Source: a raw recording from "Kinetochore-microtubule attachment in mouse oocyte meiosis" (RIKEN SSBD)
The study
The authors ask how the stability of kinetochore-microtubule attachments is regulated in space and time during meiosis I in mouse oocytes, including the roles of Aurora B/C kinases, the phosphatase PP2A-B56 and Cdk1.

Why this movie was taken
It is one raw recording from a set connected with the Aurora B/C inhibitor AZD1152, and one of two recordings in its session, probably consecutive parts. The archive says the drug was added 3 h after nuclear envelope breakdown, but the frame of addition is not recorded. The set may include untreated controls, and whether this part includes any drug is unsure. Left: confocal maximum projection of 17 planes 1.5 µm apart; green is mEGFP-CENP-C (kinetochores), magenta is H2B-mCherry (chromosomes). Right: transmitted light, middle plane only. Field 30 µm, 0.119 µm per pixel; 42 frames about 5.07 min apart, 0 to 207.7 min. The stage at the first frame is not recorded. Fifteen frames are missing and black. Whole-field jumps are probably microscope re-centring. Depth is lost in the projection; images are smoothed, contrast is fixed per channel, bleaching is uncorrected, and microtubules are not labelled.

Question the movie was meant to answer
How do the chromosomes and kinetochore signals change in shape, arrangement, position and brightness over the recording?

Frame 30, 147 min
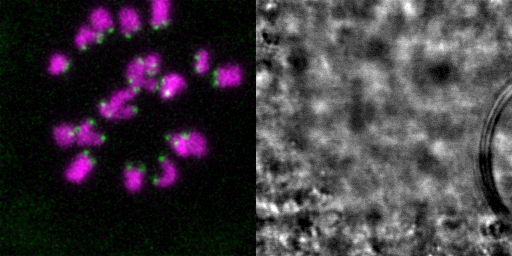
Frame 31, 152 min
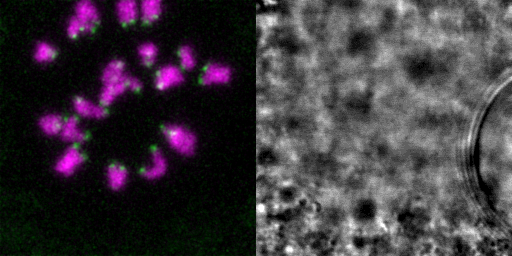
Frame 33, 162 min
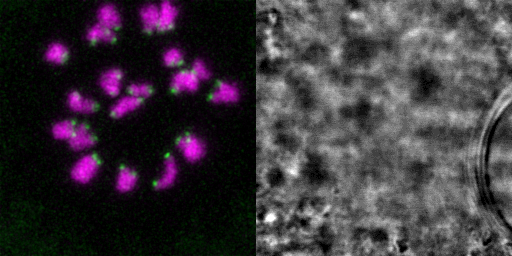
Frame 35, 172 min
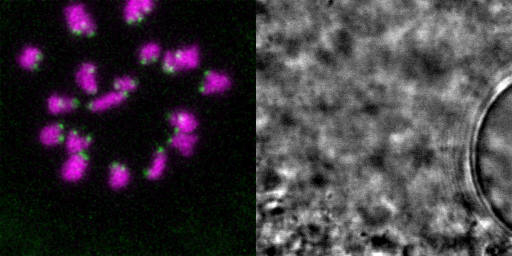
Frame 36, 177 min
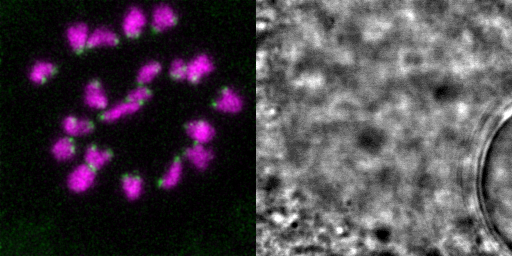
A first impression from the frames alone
The first two bivalents that look stretched lie along clearly different axes. At 162 to 177 min the central bivalent and the lower right crescent both carry CENP-C at opposite ends and look drawn out, yet by eye their axes differ by roughly 35 to 40 degrees. By 208 min most stretched bivalents lie within about 20 degrees of one axis. If the stretching is real tension, opposed pulls existed before a common bipolar axis, perhaps from local or multipolar foci, or along the curved surface of a microtubule ball. Such tension could stabilise attachments before the spindle is bipolar, which bears directly on the study's question.

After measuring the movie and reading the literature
Two early chromosome pairs open along different directions
In one mouse egg cell about two hours into its first division, two chromosome pairs have their attachment points apart along directions 33-41 degrees different; one pair is long and slim, the other looks mostly like a bent pair unfolding, and about half an hour later the elongated pairs share one direction, as expected while a two-ended spindle forms.

Mouse oocyte spindles start as a ball of microtubules without poles; bivalents form a belt around it and are stretched along one axis as it elongates (PMC12457643). The finding says the first two stretched bivalents here point in different directions, so opposed pulling may precede a bipolar axis. The tests this needs, 3D vectors and labelled microtubules, cannot be run on a maximum projection without a microtubule marker. Cause and tension stay untested.

The angle is real in 3 of 3 readable frames: 39, 41 and 33 degrees, with an error of about 4. Projection cannot make parallel bivalents look non-parallel. By 203-208 min, 10 of 10 and 8 of 8 wide pairs lie within 21 and 13 degrees of one axis. Pairs were chosen by hand, short ones left out, and the intervening frames are black. Earlier order rests on three pairs, and at 177 min it is already borderline (S 0.63, p 0.053, n=7), so a partly bipolar spindle is not excluded.

Two parts do not hold. They are not the first two: at 152 min a third bivalent is equally wide at another angle. And they are not alike. The crescent's kinetochores move from 0.9 to 3.7 um apart, while the length along its chromatin stays at 3.6-4.5 um. It mainly opened and straightened. Evidence against this is mixed: a softer path setting rises from 3.3 to 4.2 um, although a synthetic arc of fixed length under-reads similarly, and in movie L17 the crescent's contour follows its chord. Near-constant length therefore holds in 1 of 2 crescents, and I claim it only for this one. The central bivalent does get longer, 3.6 to 4.9 um, though rotation into the plane could add to this.

The best explanation is the normal change from prometaphase belt to biorientation. The nucleolus disappears at 35-41 min, so these frames are about 2-2.4 h after breakdown and probably before drug. Published work describes randomly oriented microtubules before bipolarization (PMC12214816) and inner chromosomes stretching first (cited in PMC12457643), as here. A simple tangent model fits poorly. Local foci remain possible.

One of three other movies, L17, has divergent bivalents in frame 8, but in frame 1 its wide pairs share an axis. L15 shows no clear case by eye; L2 is already aligned.

The source paper's text and figures were unavailable; only its abstract was read. What is left as new is one measured angle in one oocyte: a small case of known behaviour.

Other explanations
1. Opposed tension from local or multipolar foci before a bipolar axis (the reader's reading), about 12%. FOR: non-parallel pairs are real; three wide pairs at 152 min point at -21, 37 and 61 deg. AGAINST: the main crescent's contour does not clearly lengthen; no MTOC or k-fibre data.
2. Pull along the curved ball surface, strict in-plane tangent model, about 3%. AGAINST: tangents of a fitted ellipse are 19 and 25 deg for the crescent; observed 65 and 54. The centre bivalent, near the middle of the projection, is not a test of it. Hand points, so weakened, not excluded.
3. A bipolar spindle already present, with curved fibres or an axis tilted out of plane, about 15%. FOR: central axis (19-27 deg) is near the later axis (32-38 deg); S 0.63 in frame 36. AGAINST: at frames 31-33 the three wide pairs are scattered, with n too small to settle it. Cloud ratio 1.04-1.20 does not decide.
4. Projection or measurement artefact: a zero 3D angle is excluded by geometry and a 4 deg error. Chords, contour, thinness and S can all be changed by projection and by hand pairing.

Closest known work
Nearest opened: PMC12457643 (passages): mouse oocytes start with an apolar spherical spindle, chromosomes form the prometaphase belt, elongation then stretches bivalents; cites Takenouchi 2024 for inner chromosomes stretching earlier than outer. Same: sequence and inner-first stretching. Left as new: only the measured angle between two early bivalents in one oocyte.
PMC12214816 (opened, checks, passages): KTs surrounded by randomly oriented microtubules before bipolarization. Same scenario; no per-bivalent axis in passages read.
PMC7253481 (opened, checks, passages): kinetochore Prc1 and bipolarization in mouse MI. Same stage, different subject.
PMC6063951 (opened, a check, passages): bivalent reorientation happens frequently in MI, with periods without apparent tension. Same: changing orientation live; differs: follows one asymmetric bivalent.
PMC4501430 (not opened, abstract): multiple MTOCs fragment and regroup into two poles.
Kitajima 2011 and Takenouchi 2024 are known here only as citations.

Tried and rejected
Tangent-to-ring model: did not fit. Chromosome-cloud elongation as an axis proxy: 1.04-1.20, field edge cuts some frames, uninformative. Ridge path in frames 24-25: bend too tight (synthetic check). Central bivalent's H2B area outside frames 33-36 merges with neighbours, not used. Automatic spots include noise, so pairs were chosen by hand. Generalising 'unfolding at constant length' to other crescents: dropped, L17 went against it. Refutation by parallel tilt-corrected vectors cannot occur: parallel vectors cannot project 33-41 deg apart.

